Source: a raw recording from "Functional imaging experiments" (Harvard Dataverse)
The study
The authors imaged 27 tethered Drosophila, each expressing GCaMP6s and tdTomato in one mushroom body output neuron type (MBON03, MBON04 or MBON22). Each fly had five 5-min trials labelled alone, before, during, after-1h and after-2h. Housing and introduction of a second, freely moving fly differed between groups.

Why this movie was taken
It is one recording of many, not chosen for its content. The adult female is head-fixed on an air-supported ball; she was single-housed and never given a second fly (inferred from "iso-alone"). This is epoch 3 of 5, about 14 min after epoch 1 began; despite the file label "during", she is alone. There is no timed stimulus, and walking is not shown. Three panels show one field of MBON03 (MBON-beta'2mp) neurites. Top, green: GCaMP6s (calcium). Middle: GCaMP6s dF/F, black (0 or less) to pale yellow (2 or more); F0 is each pixel's 20th percentile over the movie, and dim pixels are damped. Bottom, magenta: calcium-insensitive tdTomato. Single-plane two-photon; 300 frames, 1.00 s apart, each averaging 8 raw frames; 0.311 µm/pixel; orientation unknown. Frames are aligned and smoothed; exposed edges are filled by reflection. Focal drift, deformation and bleaching are uncorrected, so changes shared with tdTomato may not be calcium. The authors excluded the first minute because laser-scanning onset appeared to affect fluorescence.

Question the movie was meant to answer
Does calcium in MBON03 neurites change over five minutes in a fly kept alone, and if so when and where?

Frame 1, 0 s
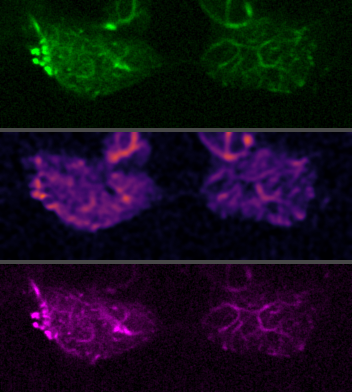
MBON03 is a mushroom body output neuron. Its dendrites gather input from Kenyon cell axons in the β'2m and β'2p compartments of the opposite hemisphere's lobe, and its axon carries the sum to the crepine and superior medial protocerebrum (PMC4273437). In other work it belongs to a glutamatergic group whose joint activation repels flies, and learning changes its odour drive (PMC4416108); lines covering fewer of these cells gave no significant aversion (PMC4273436). When the neuron depolarises, calcium enters its neurites and GCaMP6s brightens within a second or so and dims over seconds. This recording asks how much that calcium drifts or fluctuates in a fly left alone, with no stimulus to drive it.

Two neurite fields lie on either side of a nearly empty gap, probably the midline, each a fine mesh woven around unlabelled profiles. The large varicosities along the outer edge of one field are bright in tdTomato too, so much of their brightness reflects volume or expression. The looped processes above are strong in GCaMP6s but weak in tdTomato; their identity is uncertain, and one driver for this cell type can also label its neighbour MBON-γ5β'2a with some reporters (PMC4273437).

GCaMP6s begins above its baseline on both sides, moderately in the meshes and most in the loops. This could be genuinely raised calcium, but scan onset, focus or later bleaching could also produce it, so one frame cannot decide.

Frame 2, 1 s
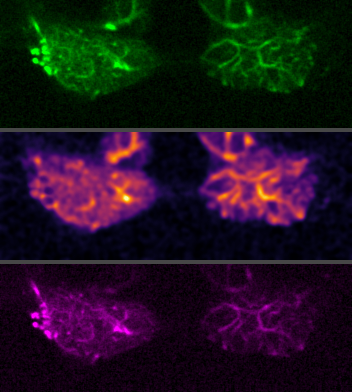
MBON03 calcium rises within one second on both sides of the gap. GCaMP6s climbs through both meshes, roughly doubling its excess in the field with curved branches, while tdTomato changes by only about a tenth and keeps its branch pattern. Bleaching or a focus shift is therefore unlikely to explain this step, whatever either added to the high starting level. Near-simultaneous rises on both sides suggest shared input to the left and right neurons, though one-second sampling cannot show which side led.

The gain is prominent along the thicker branches, at the bright junction in one field and the curved branches in the other. Depolarisation may bring in most calcium there, but fine neurites mixed with unlabelled tissue can also look weaker. The large varicosities join in more weakly: their GCaMP6s rises by about a third of its starting excess, so they probably share the drive but respond less, perhaps because of their size or calcium buffering. The upper loops gain about as much as the meshes, from a higher start.

With scanning just begun, the fly may be reacting to the laser, so this need not be spontaneous activity.

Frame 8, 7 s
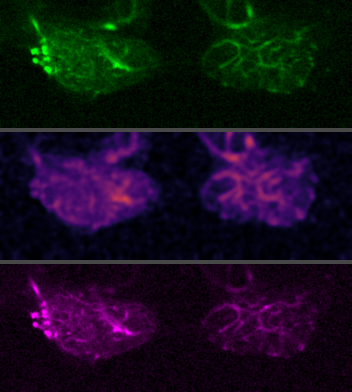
MBON03 calcium peaks at about 1-2 s and then subsides in both fields, probably because drive to the left and right neurons wanes while pumps and exchangers clear the calcium. GCaMP6s dims through the meshes over the next five seconds but stays above baseline. This is slow enough to suggest that firing tapers rather than stops, although slow GCaMP6s unbinding also stretches the fall. The two meshes decline in parallel: each keeps a little over three quarters of its excess at 4 s and about half to three fifths at 7 s. The loops differ more, since the one above the varicosity-bearing field loses two fifths of its excess by 4 s while its partner is still close to its peak.

tdTomato keeps its overall brightness and, through 6 s, much the same branch pattern, so most of this decline is probably calcium. By 7 s the tissue has moved slightly relative to the focal plane, so the last drop along individual thick branches is less certain. The varicosities also dim, more gradually than the meshes, which fits shared drive with a smaller calcium change there.

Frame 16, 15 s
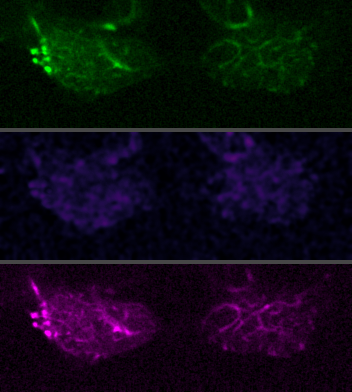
MBON03 calcium falls most of the way back to baseline in both fields, so the early episode of raised activity is probably ending on the left and right together. GCaMP6s loses much of its remaining excess between 7 and about 11 s, then fades slowly to a weak, patchy signal by 15 s. That fast-then-slow course fits drive being withdrawn while calcium is extruded and GCaMP6s releases what it has bound, perhaps with some residual firing.

tdTomato stays about as bright, and the curved branches remain sharply visible in it while their GCaMP6s fades, so bleaching or loss of focus is unlikely to explain most of the drop. The junction and curved branches, which gained strongly, also lose most, leaving calcium more even across each mesh. The upper loops stay slightly higher, as before.

Baseline here means this neuron's low level in this movie, not silence. The same fly's four other recordings also open with a GCaMP6s rise over the first 1-2 s and a decay over the following seconds, so this episode is probably tied to the start of scanning, perhaps a response to the light, rather than a spontaneous bout.

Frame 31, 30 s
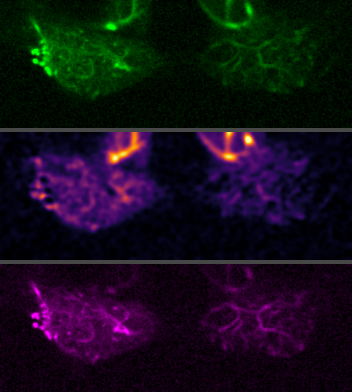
MBON03 calcium settles to its low baseline on both sides by about 18-22 s, then a second rise begins, so the neuron probably receives renewed drive without any timed stimulus. The looped processes brighten first, at about 25 s, and most strongly by 30 s. The mesh beside the varicosities follows clearly by 28 s, while the opposite mesh gains less and mostly between 28 and 30 s. This order differs from the opening episode, when the meshes dominated, so the loops may be a separate compartment of MBON03 or another neuron carrying GCaMP6s.

Some of the gain is movement: tdTomato shows the junction and curved branches changing shape and the loops becoming slightly more visible, and a dark band beside the junction marks its displacement. However, the diffuse mesh gains GCaMP6s without a matching tdTomato rise, which supports real calcium entry. A second episode weakens the idea that activity is only a response to scan onset, although this is still within the excluded first minute.

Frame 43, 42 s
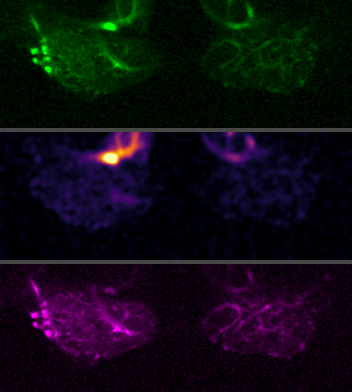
MBON03 calcium in the mesh beside the varicosities peaks near 32 s and returns almost to baseline by 42 s, so the second episode probably ends as input weakens and calcium is extruded. The opposite mesh changes less and fades mainly after 38 s. The first clear loss, between 32 and 34 s, comes while tdTomato keeps nearly the same branch pattern, so this fall in diffuse GCaMP6s is probably real. The later drop along the junction and thick branches is less certain, because tdTomato shows both fields changing shape after 34 s.

The looped processes separate from the meshes and from each other. Both sets dim by 36-38 s, but the loop above the varicosity-bearing field brightens again at its base by 40 s while its partner keeps fading. This could be local calcium entry or activity in another neuron. However, the base also becomes a more compact patch in tdTomato, so a bright process moving into focus probably contributes.

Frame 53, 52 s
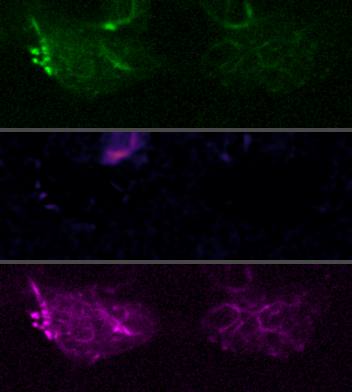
MBON03 calcium finishes its second decline and reaches its lowest level so far, probably because input is weak and extrusion now outpaces entry. The last excess GCaMP6s leaves the opposite mesh by about 45 s and the varicosity-bearing mesh by about 47-49 s. tdTomato keeps much the same brightness and branches through 50 s, so this small loss is probably mostly calcium. By 52 s both meshes sit at or below their movie baseline, but tdTomato then shows the opposite branches joined differently and the junction altered, so movement may deepen that final dip.

The looped processes outlast the meshes. The base of the loop above the varicosity-bearing field dims steeply until 45-47 s, then slowly, and remains raised at 52 s; its partner nearly reaches baseline by 49-50 s. The base's tdTomato patch also loses nearly half its brightness between 41 and 47 s, so a process leaving focus, or GCaMP6s light leaking into the tdTomato channel, could account for the shared change, and the size of the calcium fall there is uncertain. The longer-lasting signal still fits a separately driven compartment or another neuron, which these frames cannot distinguish.

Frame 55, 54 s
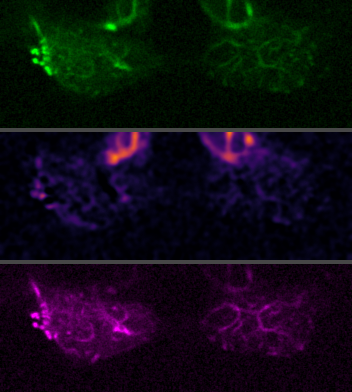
Calcium probably rises again in the looped processes on both sides, ending the quiet spell with a third episode that no timed stimulus explains. Between 52 and 54 s GCaMP6s climbs steeply along both loops, including the one that had nearly reached baseline, while the two MBON03 meshes gain much less. The loops are stronger here, but the meshes start within about the same second, so these frames do not establish that the loops began first. The joint rise suggests input shared across the midline.

The brain moves abruptly as this rise begins: at 53 s tdTomato shows both branch patterns distorted, so the loop base's brief flare and the patchy mesh signal then are unreliable. By 54 s the opposite branches largely regain their 52 s form. In the partner loop tdTomato gains far less than GCaMP6s, which supports real calcium entry; in the loop above the varicosity-bearing field the two channels rise more nearly together, so its gain is less certain. The junction remains altered, making the nearby mesh gain less certain too. Such motion could accompany a movement by the fly that also drives these neurites, but her behaviour is not shown.

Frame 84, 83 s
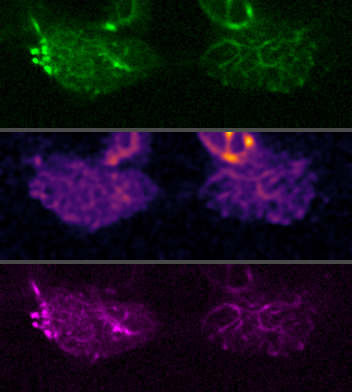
MBON03 completes its third calcium episode and enters a fourth after the excluded first minute, so scan onset alone becomes a poorer explanation than recurring drive. The looped processes keep climbing after 54 s, and both meshes reach a broad plateau from about 56 to 66 s. The loop above the varicosity-bearing field is highest near 64 s, after its partner has dimmed. The opposite mesh makes a last rise at 66-67 s; tdTomato brightens there by about a tenth as the tissue shifts, so focus contributes. Calcium then falls everywhere, nearly reaching baseline by 73-78 s. tdTomato shows the junction and opposite branches reshaped at 68 s, so movement probably exaggerates the loops' steep drop.

At about 79 s both fields are abruptly displaced for a second or two, in much the same way as at 53 s, and calcium rises immediately afterwards. The loops brighten first, by a second or two, and both meshes follow by 82-83 s. The gain outlasts the displacement and tdTomato does not brighten to match, which supports real calcium entry. Broad, bilateral recruitment suggests common input, perhaps from Kenyon cells or a change in the fly's state linked to the movement. This time the partner loop is stronger, so the two loops share timing but not strength.

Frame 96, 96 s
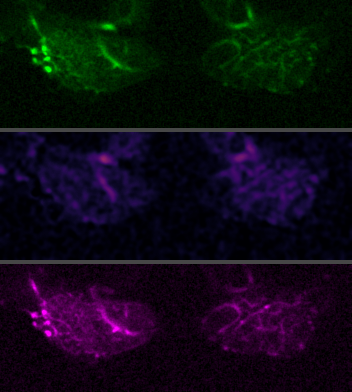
MBON03 completes its fourth calcium episode, with the two sides reaching their maxima about four seconds apart, so the left and right neurons probably share input but differ in its timing, strength or calcium clearance. Both meshes rise to a shared crest at about 84 s, the highest point for the varicosity-bearing mesh, which then declines. The opposite mesh dips briefly and rises again to its own maximum near 88 s, with a smaller second crest in the loop above it. Relative to tdTomato the second crest remains, so it is probably real. The partner loop peaks together with the varicosity-bearing mesh at 84 s, so the loops run ahead only during the rise.

Calcium then drops everywhere between 89 and 96 s to a weak remnant, probably as drive wanes and extrusion catches up. Diffuse mesh GCaMP6s falls while tdTomato stays about as bright, so most of that loss is probably real. However, tdTomato shows both fields reshaped from 91-93 s; the junction becomes a long diagonal process, and the remaining GCaMP6s streak there and raised loop base may partly reflect focus.

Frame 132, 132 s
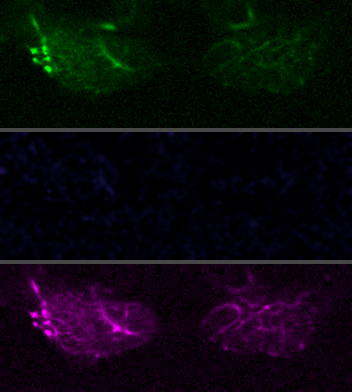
MBON03 calcium passes through a fifth episode and then reaches deep quiet again, so its drive probably recurs without an outside stimulus. After the fourth episode fades by 102-108 s, both fields are abruptly displaced at 109-110 s, and GCaMP6s climbs through both meshes and both loops within two seconds. The signal is strong by 112 s and still so at 114 s, with the partner loop strongest. By then tdTomato has returned to its 108 s branch pattern while GCaMP6s stays high, supporting real calcium entry. Most of the gain is gone by 120 s, and both sides are at baseline by 132 s, probably as input stops and extrusion catches up.

The mesh episodes so far fall roughly 26-30 s apart, suggesting a slow rhythm in network input or the fly's state, though this is a small sample and the first may be due to scan onset. From 116 to 121 s the opposite mesh keeps more GCaMP6s, also relative to tdTomato, as it did late in the fourth episode, which modestly strengthens the side difference.

Similar displacements preceded the rises at 53 and 79 s, hinting that a body movement or arousal accompanies the drive. Another at 128 s brings only a faint, brief gain in the varicosity-bearing mesh, so movement is not enough by itself. The junction streak around 126 s appears with the long diagonal form in tdTomato, so focus probably explains much of it.

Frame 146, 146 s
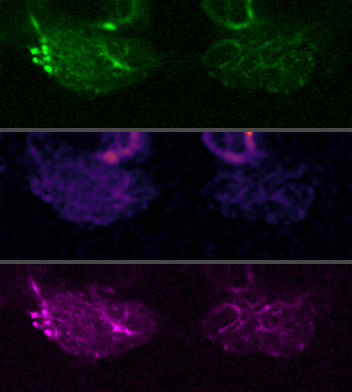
MBON03 stays quiet until about 137 s, then enters a sixth calcium episode, probably because shared drive returns to both sides. GCaMP6s in both loops begins to rise by 139 s and climbs steeply by 144 s. The meshes show only faint, patchy gains until 141 s, then brighten broadly between 141 and 146 s, most in the varicosity-bearing field. Loops also led the second and fourth episodes by a second or two, which fits an earlier-recruited compartment or another neuron, though greater sensitivity to weak input could look the same.

tdTomato gets no brighter across the meshes, so the diffuse gain is probably real calcium entry. No abrupt tissue displacement comes just before this rise, so such movement is not required for an episode. The junction streak at 141-144 s is less certain, and by 146 s tdTomato shows the thick branches reshaped on both sides.

The meshes are at their highest here 32 s after their strong signal at 114 s, so my 26-30 s spacing looks approximate; recurrence is better supported than a fixed rhythm.

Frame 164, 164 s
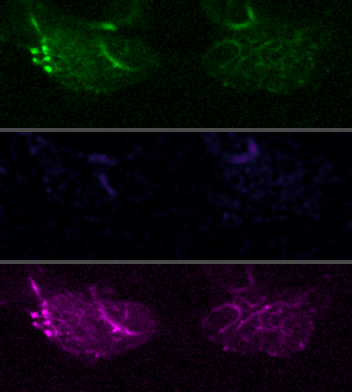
MBON03 completes its sixth calcium episode, with the two sides diverging before they rise together. At 147 s GCaMP6s surges through the varicosity-bearing mesh to its highest level of the episode while the opposite mesh stays low and the partner loop dims, then half of that gain is gone by 150-151 s. tdTomato brightens there by less than a tenth, so this is probably a real one-sided burst, though tissue reshaping may sharpen it. Both meshes then rise together from 152 s. The varicosity-bearing mesh crests again near 154 s and loses most of its excess by 160 s; the opposite mesh crests near 156-157 s and keeps more signal at 161 s. A similar lag ended the fourth and fifth episodes, which strengthens a side difference in drive or clearance. Diffuse tdTomato changes little while GCaMP6s falls to near baseline by 164 s, so most of the loss is probably calcium, cleared as input stops.

The loops peak around 152-155 s. Near the varicosity-bearing field, the arm fades before the base, but tdTomato shows the junction lengthening by 158 s, so focus may help sustain both the base and the junction streak.

The joint crest comes about 40 s after the strong signal at 114 s, further weakening a fixed rhythm.

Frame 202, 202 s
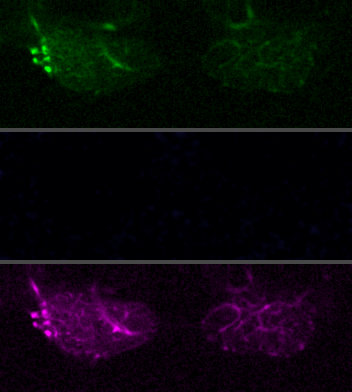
MBON03 stays quiet or nearly so for almost this whole interval, the longest lull so far, so its shared drive probably weakens or stops. After the sixth episode clears by about 170 s, no strong bilateral rise follows. About 50 s have now passed since that episode's last crest, which argues further against a fixed rhythm and favours irregular bouts, perhaps tied to the fly's state. A brief tissue displacement at 167 s brings no episode.

Two weak rises interrupt the lull. At 173-175 s both meshes brighten faintly, a trace of shared input. From 183 s the opposite mesh gains GCaMP6s, patchily at first, then diffusely and together with the loop above it at 187 s, and all of it is gone by 191 s. The varicosity-bearing mesh shows only faint traces. tdTomato keeps its branch pattern and does not brighten at 187 s, so this is probably real calcium entry confined mainly to one side. It suggests input to one neuron, or shared drive too weak to recruit the other.

By 202 s GCaMP6s in both meshes and both loops lies at or below baseline. tdTomato remains nearly as bright, so low calcium is likely, although GCaMP6s bleaching could deepen this floor. The loops quieten too, consistent with input shared with the meshes.

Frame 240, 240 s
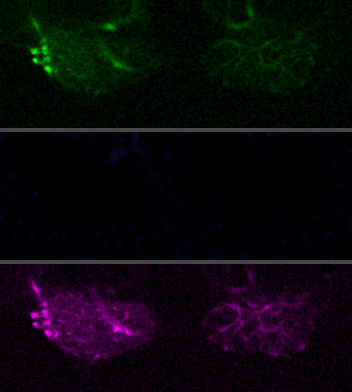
MBON03 extends its quiet spell: about 85 s have now passed since the sixth episode's last crest without another strong bilateral calcium episode. The earlier bouts took many seconds to rise and clear, so one of that size would probably have been caught, though a brief event could be missed. Shared drive seems to stay weak, perhaps because the fly has entered a calmer state or adapted to scanning.

The tissue is abruptly displaced at 218 s, in the same way as at 53, 79 and 109 s. This time only the looped processes respond: GCaMP6s rises faintly in both at 219-220 s and lingers, mainly at the far end of the partner loop, until about 228 s, with a brighter spot there at 227 s. The meshes gain only scattered traces along branches that the displacement moved. Weak input reaching the loops but not the meshes would fit their frequent earlier lead. However, the brightest part lies at the field's edge, where a small shift could bring new tissue into view, so movement may explain much of it. A displacement without an episode again shows that movement alone does not recruit MBON03.

At 240 s the other loop is barely raised, too little to call a new episode.

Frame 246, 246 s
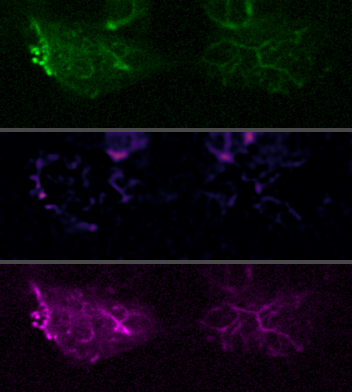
MBON03 calcium rises weakly on one side only, ending the quiet spell there without the bilateral recruitment of earlier episodes. GCaMP6s brightens at the far end of the partner loop at 241 s, spreads diffusely through the opposite mesh at 242 s, is highest there around 243-244 s and is fading by 245 s, while the loop stays raised. The varicosity-bearing mesh remains near baseline throughout. tdTomato keeps much the same branches on both sides through 245 s, so this is probably real calcium entry. The small, brief rise suggests weak drive reaching one neuron, or a shared input too weak to recruit the other. It repeats the one-sided pattern of 183-189 s on the same side, and the loop leads its mesh by a second at most.

At 246 s both loop bases and scattered neurites brighten abruptly, but tdTomato shows the junction crossed by new processes and the opposite branches joined into one long path, the same displacement as at 53, 79, 109 and 218 s. Movement therefore probably explains much of the patchy mesh signal; renewed calcium entry in the loops remains possible.

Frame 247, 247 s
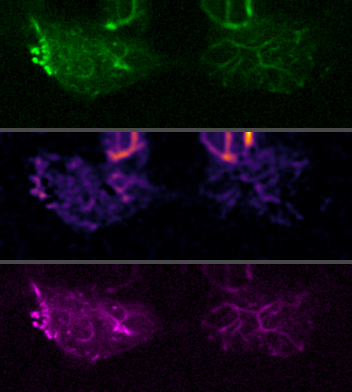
MBON03 begins a seventh bilateral calcium episode, ending about 95 s without a strong one, so shared drive probably returns to both sides. Within one second GCaMP6s climbs steeply along both loops, most at the far end of the partner loop, and rises more weakly but diffusely through both meshes. The loops again lead in strength, as in the third episode, consistent with a compartment or another neuron that responds more readily to the same input.

tdTomato shows the junction and opposite branches changing shape again, so gains along individual thick branches are unreliable. Its loops gain much less than GCaMP6s, however, and its diffuse mesh signal does not brighten to match, which supports real calcium entry. The loop rise I left uncertain at 246 s therefore now looks largely genuine. This is the fourth bilateral episode to start within a second or two of an abrupt tissue displacement, after those at 53, 79 and 109 s, so a movement by the fly or a change in arousal probably accompanies the drive. Similar displacements at 128 and 218 s brought little, and her behaviour is not shown.

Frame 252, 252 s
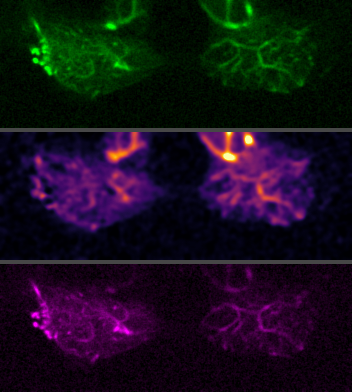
MBON03's seventh calcium episode keeps building on both sides, so shared drive is probably sustained and calcium entry still outpaces extrusion. GCaMP6s rises fastest from 247 to 249 s, then more slowly. The opposite mesh gains more, in its curved branches and in the diffuse neurites between them, and is at its highest here at 252 s. The varicosity-bearing mesh climbs less and more patchily until it brightens evenly at 251-252 s. The sixth episode had the varicosity-bearing side rising first, so neither neuron consistently leads or dominates; the balance of input probably varies between bouts.

The brightest parts of the partner loop's base and far end reach the top of the displayed range by about 249 s, so any further rise there is hidden. The other loop's base levels off and dips slightly by 251 s.

tdTomato in the opposite mesh recovers by about a tenth from its displaced low at 247 s, with another dip and reshaping at 249-251 s, while the mesh's GCaMP6s excess grows about fourfold. Focus is therefore unlikely to explain the overall gain, though it affects individual branches and the junction.

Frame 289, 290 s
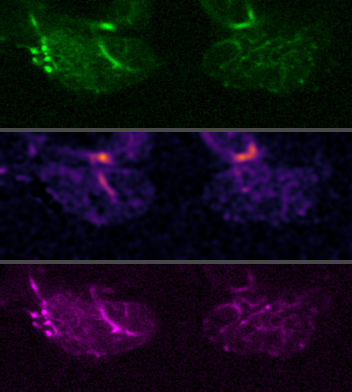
MBON03 stays active on both sides for most of this interval, so shared drive probably weakens and returns before the seventh episode has cleared. GCaMP6s is highest in the meshes near 253 s, and the partner loop peaks near 262 s. Both meshes then sag together to a low near 273 s, at roughly half their earlier level; the partner loop dips too, and the other loop less. The partner loop recovers by 275 s, about two to three seconds before the meshes, which strengthen to a second crest between 278 and 285 s, the opposite one most. tdTomato keeps similar brightness and branches, supporting renewed calcium entry.

From 288 to 290 s both meshes lose nearly half of this signal although diffuse tdTomato persists, so most of the drop is probably real. They remain clearly above the floor of the long quiet spell, so the neuron is not yet silent. tdTomato also shows the long diagonal junction again, so focus probably contributes to the streak there and perhaps the remaining loop-base signal.

The two sides sag to the same level at 273 s, weakening my idea that the opposite mesh's calcium consistently clears later. The renewed strong signals also make bleaching an unlikely main cause of the earlier long quiet spell.

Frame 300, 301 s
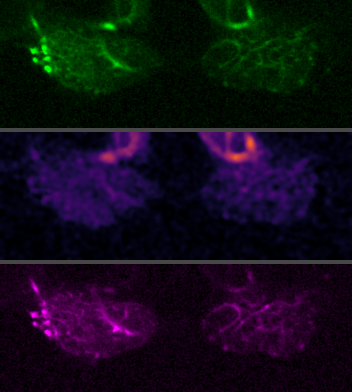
MBON03 calcium keeps sinking until 295-296 s, then begins a modest eighth bilateral rise as the recording ends, so shared drive probably returns after a short pause. It does not reach the floor of the long quiet spell: the varicosity-bearing mesh falls to about half its 290 s level, while the opposite mesh falls less. Part of the opposite mesh's persistence is focus, since its tdTomato brightens by about a tenth near 294 s. The junction streak and the bright loop base beside it persist through 294 s. The streak then vanishes by 296 s, as tdTomato shows the long diagonal process giving way to the shorter junction, which strengthens focus as the main cause of the streak.

Both loops gain GCaMP6s from 296 s, and the partner loop is strongest near 299 s and slightly dimmer at 301 s. The varicosity-bearing mesh brightens diffusely from 297 s, in step with the loops, and is highest here at 301 s; the opposite mesh gains less and later. tdTomato keeps similar brightness and branches after 296 s, supporting real calcium entry. Tissue again moved just before a rise, though here it was returning from the long diagonal form rather than making the jump seen at 53, 79, 109 and 246 s.

Over five minutes alone, this fly's MBON03 shows irregular, mostly bilateral bouts, with the loops rising before or with the meshes, around one long lull. Their internal trigger remains unidentified.

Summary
MBON03 pools Kenyon cell input in its dendrites and, in other work, belongs to a glutamatergic group whose joint activation repels flies (PMC4416108). Depolarisation admits calcium, which GCaMP6s reports until extrusion clears it.

In this fly, calcium in the two neurite meshes rose and fell in bouts lasting many seconds. The first, peaking at 1-2 s, also opens the same fly's four other recordings, so it is probably tied to scan onset. Later bouts peaked near 32 s, on a plateau from 56 to 67 s, and near 84-88, 112-116 and 147-157 s, returning to or near baseline between most of them. A long lull followed, broken by a faint bilateral flicker at 173-175 s and weak, probably real rises mainly on one side near 187 and 243 s. A strong bilateral bout began at 247 s, sagged by 273 s, recovered by 279-285 s and sank by 295 s without reaching the floor of the lull. A modest rise was under way at the end.

Both sides usually took part, suggesting shared input, but strength and timing differed between them. Four strong bouts began within a second or two of an abrupt tissue displacement. The drive may therefore accompany unseen behaviour or arousal; this movie cannot identify it.

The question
The movie answers partly. Calcium in MBON03 almost certainly changes while the fly is alone: diffuse mesh GCaMP6s is raised at 84, 114, 154, 253 and 284 s and at or near baseline at 132, 202 and 240 s, while tdTomato changes by only about a tenth. These examples lie outside the excluded first minute, so scan onset cannot explain them. Changes are mostly bilateral and spread through both meshes, and after the first minute the two meshes rise and fall closely together.

Exact locations are less certain. Thick branches, the junction streak and parts of the loops change with focus, as tdTomato shows at 53, 79, 109, 128, 218 and 246 s. The loops may not belong to MBON03, and the tdTomato signal of the loop above the varicosities follows its GCaMP6s so closely that movement or light leaking between channels cannot be excluded. One fly, without behaviour or comparison flies, cannot show that isolation causes these bouts.

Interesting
Abrupt, stereotyped tissue displacements came just before the rises at 53, 79, 109 and 246 s. The calcium outlasted each displacement, so focus is not the whole cause. Those at 128 and 218 s brought little, and the bout from 139 s had none, so movement is neither sufficient nor necessary. Across this fly's five recordings, mesh GCaMP6s relative to tdTomato rose on average after such shifts, more than at random times, even with this recording left out. In other work, several mushroom body dopamine neurons are active with walking (PMC10168698), so movement or arousal could drive MBON03. Confidence is moderate for the association and low for its cause. Aligning tdTomato-corrected volumes with ball rotation and video, in many flies, would test this.

The loops rise before the meshes by about one to a few seconds in some bouts (25, 79, 139 and 247 s) but together with them in others (53 and 109 s). They could be a more excitable MBON03 compartment or another neuron, such as the neighbouring MBON-γ5β'2a that one driver for this type can also label (PMC4273437). Confidence in an occasional lead is moderate, and low for its cause. Single-cell labelling with faster volumetric imaging would test it.

The two sides share bouts but not their balance: the opposite mesh rises almost alone near 187 and 243 s and often fades later, whereas the varicosity-bearing mesh surges alone at 147 s. Left and right MBON03 may weight common input differently. Confidence is moderate; bilateral imaging of Kenyon cells and MBON03, with silencing on one side, could separate input from clearance.

